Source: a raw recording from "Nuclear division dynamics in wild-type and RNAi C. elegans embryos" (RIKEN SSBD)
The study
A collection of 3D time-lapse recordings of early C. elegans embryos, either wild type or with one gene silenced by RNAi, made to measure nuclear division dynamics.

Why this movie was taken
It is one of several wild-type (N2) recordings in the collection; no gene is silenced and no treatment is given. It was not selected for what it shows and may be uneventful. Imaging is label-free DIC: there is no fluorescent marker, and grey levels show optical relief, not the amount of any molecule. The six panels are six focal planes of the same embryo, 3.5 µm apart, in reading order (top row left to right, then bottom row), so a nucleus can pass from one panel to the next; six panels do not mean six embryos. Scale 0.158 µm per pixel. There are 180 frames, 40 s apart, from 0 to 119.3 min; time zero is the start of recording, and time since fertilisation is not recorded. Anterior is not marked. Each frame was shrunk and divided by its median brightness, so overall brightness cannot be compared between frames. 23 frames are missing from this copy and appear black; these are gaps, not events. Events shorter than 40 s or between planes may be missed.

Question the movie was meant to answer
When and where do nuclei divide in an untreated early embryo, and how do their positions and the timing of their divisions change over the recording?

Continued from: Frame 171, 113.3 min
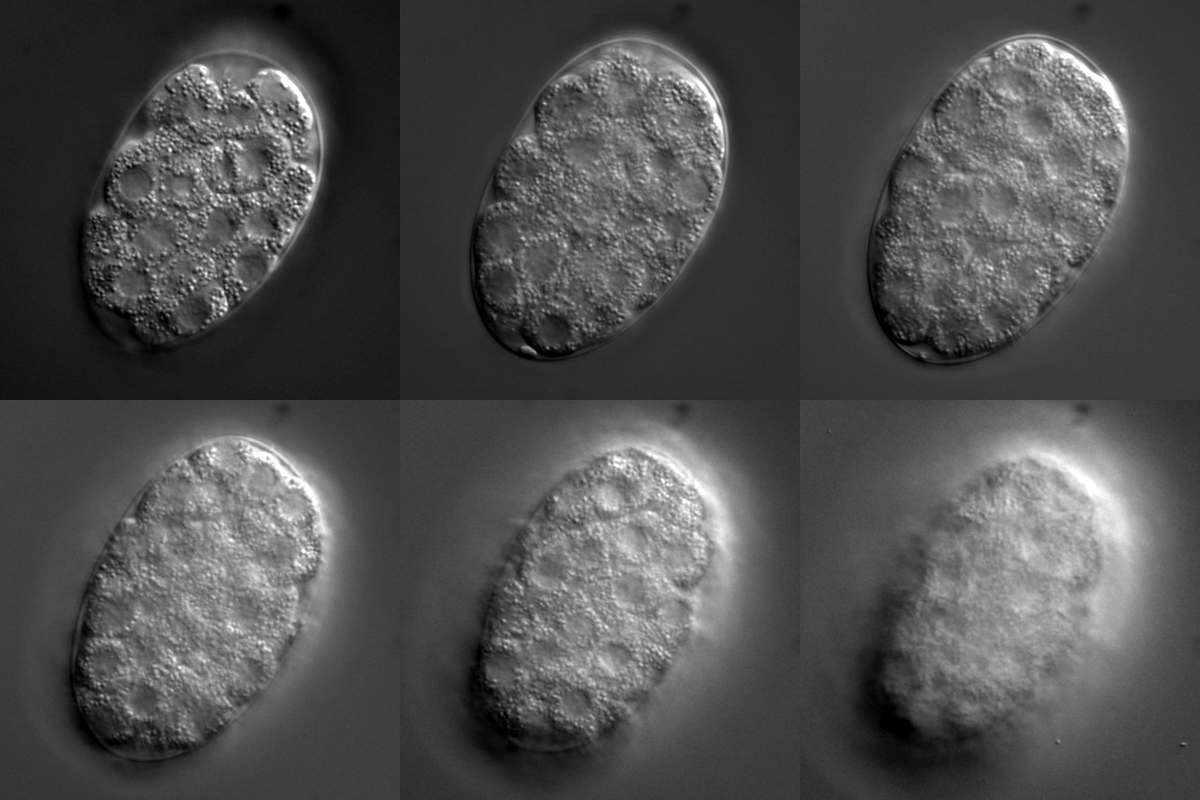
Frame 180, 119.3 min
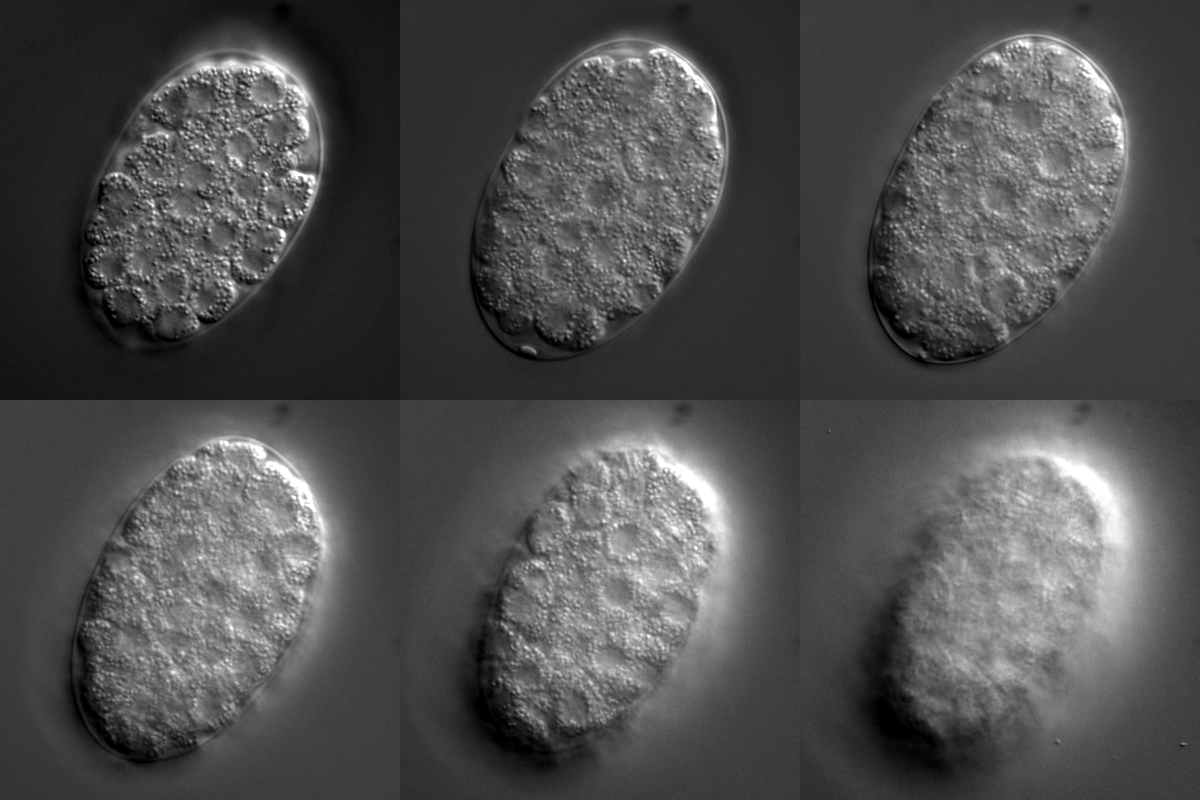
The AB lineage is carrying out its next mitosis, moving from about 32 toward 64 cells. Across the left surface, the large nuclei were mostly lost between 113.3 and 116.0 min. Clear, elongated zones followed, one stretching along the embryo margin at 117.3 min as an anaphase or telophase spindle would. By 118.6-119.3 min many smaller nuclei in small, rounded, notched cells had replaced them. Anterior-pole cells kept round nuclei slightly longer than posterior ones, but had also split. Envelope breakdown thus probably fell near 113-116 min, about 27 min after the previous round, a little longer than that cycle's roughly 25 min.

Several interior cells instead keep large, crisp nuclei throughout. They are probably E or MS descendants, whose schedules differ from AB's. Deeper, right-side divisions are harder to confirm. Further gastrulation movements and the later positions of P4 and D remain unestablished as recording ends.

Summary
The embryo divides one cytoplasm into ever smaller cells inside a rigid eggshell. Spindle position sets unequal cell sizes, and each lineage runs its own cell-cycle clock. P0's pronuclei, already apposed at 0 min, centred and rotated, and P0 split into a larger AB and smaller P1 by 8 min. AB divided at 19-20 min and P1 about 2.7 min later, giving the four-cell rhombus. ABa and ABp divided with a left-right skew at 32-34 min, EMS at 37-38 min and P2 near 41 min. AB cells then divided in near-synchronous waves, with envelope breakdown near 46, 62-63, 86-89 and 113-116 min. MS, E and C divided between these waves, and P3 near 66 min, apparently into D and a smaller P4. Between rounds, nuclei reformed and swelled while cells flattened together. The presumed E cells moved inward from about 77 min, consistent with gastrulation. PAR polarity, dynein and actomyosin probably drive the asymmetries and furrows, but DIC shows only their mechanical results.

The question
Partly answered. Up to eight cells, the frames show clearly when and where nuclei divide: P0 off-centre along the long axis (3-8 min), AB skewed (17-20), P1 toward the posterior (19-23), ABa and ABp across depth (30-34), EMS along the anterior-posterior axis (35-38) and P2 posteriorly (38-42). Intervals between envelope breakdowns, from P0 through successive AB rounds, run about 14, 14, 16, 16-17, 25 and 27 min, so cycles lengthen and lineages separate in time. After about 55 min, nuclei become smaller, more numerous and dispersed through depth. The deepest planes are blurred and frames are missing, so these rounds are timed as waves. P4 could be followed, with some uncertainty, to about 98 min; the later fates of P4 and D were not resolved.

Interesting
1. AB cycle length seems to jump from about 16 to 25 min after the 62-min round, rather than lengthening smoothly. In other work, AB intervals lengthen gradually as cells shrink, about 20% per volume halving, through longer intermitotic phases [PMC4309120], so the step here is larger than that trend. It could reflect a threshold in cell size or DNA-to-cytoplasm ratio, or longer S phase. Moderately sure, as wave times are approximate. Test with histone-GFP and PCNA-GFP lineage tracking in embryos of altered size, and with chk-1 RNAi.

2. P2 slid dorsally as ABp rounded (28-30 min), then was displaced ventrally as ABpr formed (32-35 min). Neighbours' divisions may push P2 mechanically while its signalling contacts persist. The movement is clear but its cause is uncertain, and embryo rolling could contribute. Test with membrane markers, ABp ablation or delayed division, and eggshell removal.

3. Cells repeatedly notched apart in mitosis and flattened together in interphase, most clearly at 46-54, 64-69 and 113-119 min. Cyclic cortical tension could periodically loosen tissue and permit rearrangement. Confident of the cycle, speculative about function. Test with NMY-2 and HMR-1 imaging, laser ablation, and mild inhibition of rounding.

